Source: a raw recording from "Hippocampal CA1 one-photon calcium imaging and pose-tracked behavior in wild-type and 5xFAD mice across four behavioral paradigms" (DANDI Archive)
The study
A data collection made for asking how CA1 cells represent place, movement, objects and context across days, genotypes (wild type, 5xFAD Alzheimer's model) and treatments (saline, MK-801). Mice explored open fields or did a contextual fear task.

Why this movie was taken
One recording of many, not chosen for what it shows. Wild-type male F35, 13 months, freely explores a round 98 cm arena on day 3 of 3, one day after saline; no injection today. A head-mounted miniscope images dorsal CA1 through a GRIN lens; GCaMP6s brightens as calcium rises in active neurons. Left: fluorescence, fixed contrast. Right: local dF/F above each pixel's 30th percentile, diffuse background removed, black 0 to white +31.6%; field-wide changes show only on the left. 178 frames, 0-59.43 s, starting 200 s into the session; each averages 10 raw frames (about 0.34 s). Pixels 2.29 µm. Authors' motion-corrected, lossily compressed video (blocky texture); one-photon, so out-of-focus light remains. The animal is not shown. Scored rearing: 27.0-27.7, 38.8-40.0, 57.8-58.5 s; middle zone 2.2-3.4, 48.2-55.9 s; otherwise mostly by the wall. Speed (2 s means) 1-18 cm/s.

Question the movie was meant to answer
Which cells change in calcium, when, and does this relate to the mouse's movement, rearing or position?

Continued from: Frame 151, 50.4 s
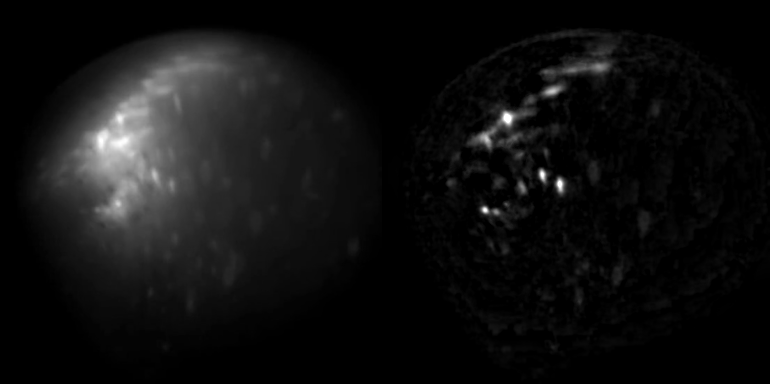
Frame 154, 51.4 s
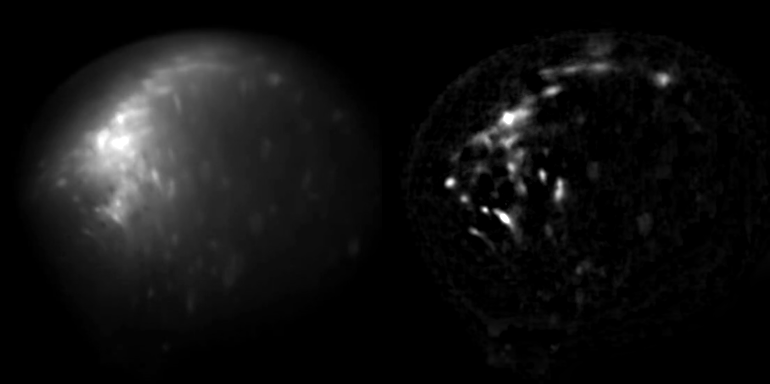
CA1 recruits many cells at once while the mouse is in the middle zone, more than 2 s after entry. The area of strongly raised fluorescence roughly doubles between 50.4 and 51.4 s, to its highest level so far, whereas field-wide raw fluorescence gains only about 5%. This is therefore mainly a change in which cells fire, not the diffuse running-related signal.

Among the lower cells, an elongated body goes from faint at 50.4 s to very bright by 51.0 s and stays there, as expected of a spike burst; its tapering tail may be a dendrite. The compact spot beside it, which I had left unconfirmed, dims but persists as the field-edge rim weakens, making real activity more plausible. The round cell at the flank's outer edge climbs to bright by 51.4 s; it is the same cell that fired as the rear ended at 40 s, so rearing is not needed for it. An isolated cell far beyond the outer band, active at 10.1 s, rises again and emerges in raw fluorescence.

A chain of small bodies below the flank brightens together more softly, so out-of-focus neurons may contribute. In the inner pair, the brighter cell dims as a second bright part appears just below it, perhaps another cell.

The scattered onsets could include fields in the zone's interior, but one visit cannot show this.

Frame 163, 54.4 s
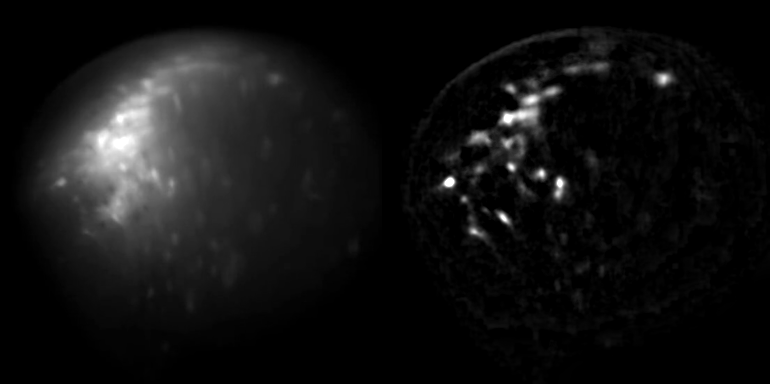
CA1 keeps an unusually large set of cells active while the mouse remains in the middle zone, and one close pair fires in sequence. In the inner pair, the lower body that had just appeared climbs to very bright by 52.4 s while its upper partner is dim. The upper one then rises sharply by 53.1 s and stays high as the lower fades by 54.4 s. This reversal supports my suggestion of a second cell, and it is the second burst from the upper one since entry.

The round cell at the flank's outer edge brightens further by 52.4 s, then declines only slightly in raw fluorescence, which suggests continued firing. The isolated far cell stays raised too. The elongated lower cell fades over about 3 s, as calcium clearance would predict, while a tailed profile beside it peaks around 53 s.

From 53.4 s another flank cell climbs and is very bright by 54.4 s, joined by new patches and a loop. The edge rim strengthens then, but rims also grow with overall brightness, so refocusing is possible rather than shown. The mouse moves at 7-12 cm/s throughout, so running and zone-interior fields could both sustain this activity, and one visit cannot separate them.

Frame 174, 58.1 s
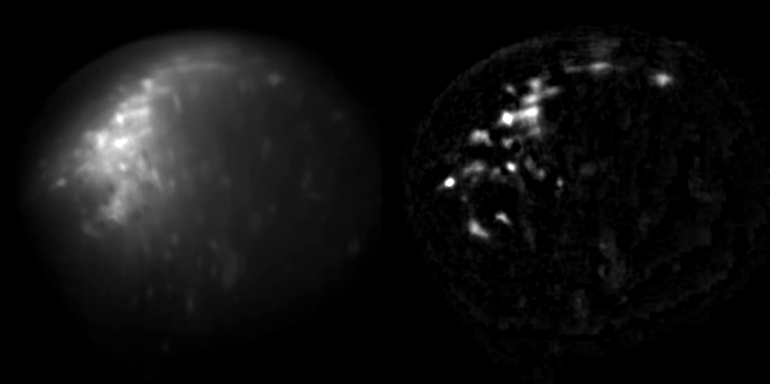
CA1 activity reaches its highest level of the recording so far near 55.5 s, then eases as the mouse leaves the middle zone at 55.9 s. Between 54.4 and 55.7 s several flank cells brighten together and hold, one of them the inner-band cell that fired near 15 and 30 s. Field-wide raw fluorescence peaks with them and falls about 9% by 58.1 s, perhaps because neuropil or deeper activity subsides after exit.

The inner pair's upper body fades from 55.1 s to a faint spot by 58.1 s, as calcium clearance would predict. Beside the elongated lower cell, a new small body appears at 55.4 s, centred about 16 µm away, while the elongated cell itself keeps declining; the curved shape is therefore probably two neighbours, not a second burst. The tailed profile near it rises from 56.7 s, is brightest near 57.4 s and then dims slightly. Its rise comes after the zone exit and about a second before the rear at 57.8 s, so the rear did not start it.

The flank's outer round cell and the far cell remain raised after the exit, which weakens my zone-interior suggestion, although slow indicator decay and repeated firing could extend their signals. The loop breaks up, so I would not treat it as one structure.

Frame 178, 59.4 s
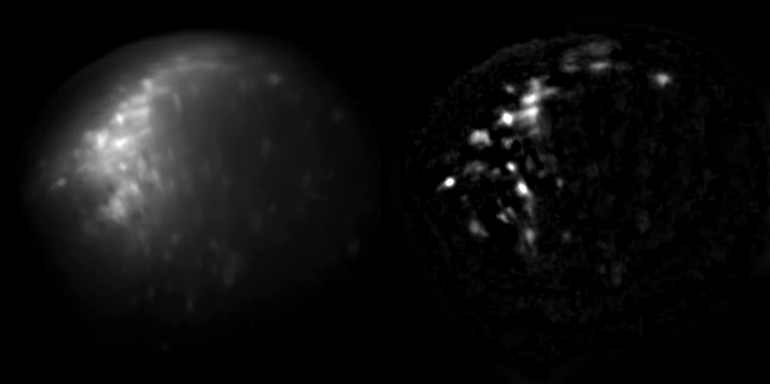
CA1 fires again a cell just inside the flank, around and after the end of the third rear (57.8-58.5 s). A faint streak there at 58.1-58.4 s gains a compact core by 58.8 s, which climbs to very bright by 59.4 s, with a clear rise in raw fluorescence, as expected if continued spiking sums calcium. The core lies where the one that emerged near 42.5 s was, so this is probably the same neuron; its earlier burst came about 2 s after a rear had ended, which argues against a fixed link to rearing. A tapering tail and a separate spot along the same line brighten too, perhaps a dendrite and a second neuron.

Field-wide raw fluorescence falls about 9% as the mouse slows to about 5 cm/s. The curved lower pair dims gradually, as calcium clearance would predict, while the tailed profile fades. Thin pieces appear among the lower cells, which may include a focus change. The main flank cells and the far cell remain raised.

Onsets have now fallen near all three rears, but across the minute about as many would be expected there by chance. Sequential and repeated firing by individual cells is well supported, and the diffuse signal follows running; tuning of single cells to rearing or place is not established.

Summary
Dorsal CA1 shows two kinds of activity. Individual neurons fire in sparse bursts: calcium enters, GCaMP6s brightens quickly, and half the signal fades in about 2.5-3.5 s in the cleanest cases. Most are probably pyramidal cells, though the promoter does not exclude interneurons. Under them, a diffuse signal rises and falls across the whole field by up to about 40%, following running with roughly a 1 s lag. It climbs with the sprints near 3, 10, 29 and 47 s and is lowest at 36.9 s, when the mouse is nearly still. The active set changes throughout, but the same sites recur: the lower trio member at 0 and 22 s, a small cell below it at 6, 23.8, 27.9 and 45.3 s, a cell beside the trio at 4.4 and 47.3 s, and the outer round cell at 40 and 51.4 s. Strongly raised fluorescence almost vanishes at 35-38 s and is greatest at 51-58 s, during and just after the second middle-zone visit.

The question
Partly answered. The clearest single-cell changes are at 13.1, 15.4, 33.2, 46.3 and 53.1 s. Movement: field-wide fluorescence follows speed (correlation 0.82 in the sparsely active half of the field), and the same direction held in five other recordings, including this mouse a day earlier. Detected cell onsets were also about twice as frequent above 6 cm/s (1.9 against 0.8 per second), though some strong bursts came at near rest (26.2, 33.2 s). Rearing: onsets near the three rears were about what chance predicts (16 against 13). Position: 21 of 88 onsets fell in the second middle-zone visit, against about 11 expected, but it was one visit, the mouse was moving, and several cells stayed raised after exit. Only 2 s mean speed and coarse zones are available, so place tuning remains untested.

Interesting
1. The whole field brightens with running. Out-of-focus neurons and neuropil could be driven by locomotion; in other work CA1 place-cell rates rise with speed [PMC6989659], as does the activity of parvalbumin interneurons [PMC10808551]. Axial brain movement could also contribute. Hippocampal blood flow also follows running by 0.8-1.6 s in rats [PMC7713412], but more blood should darken the image. I am confident of the link, not of its cause. A calcium-insensitive reference channel and cell-type-restricted GCaMP would separate these.

2. Close neighbours, about 10-20 µm apart, led in turn (26-29, 46-54 s), and what looks like one cell re-firing can be the cell beside it. They could have separate inputs or compete through local inhibition; two-photon work found neighbouring CA1 place cells no more alike than distant ones [PMC12933062]. I am fairly confident of separate cells. Source extraction over the whole session would test this.

3. A large group became active during the second middle-zone visit and stayed raised for seconds, while the brief first visit had no such effect. It could reflect place, route, running or slow calcium decay. Confidence is low. Repeated visits matched for speed, with registered cells, would help. Field-edge rims partly follow overall brightness, so they are weak evidence of focus shift, except at 38.6-40.0 s, when the upper image border moved by about 6 µm.

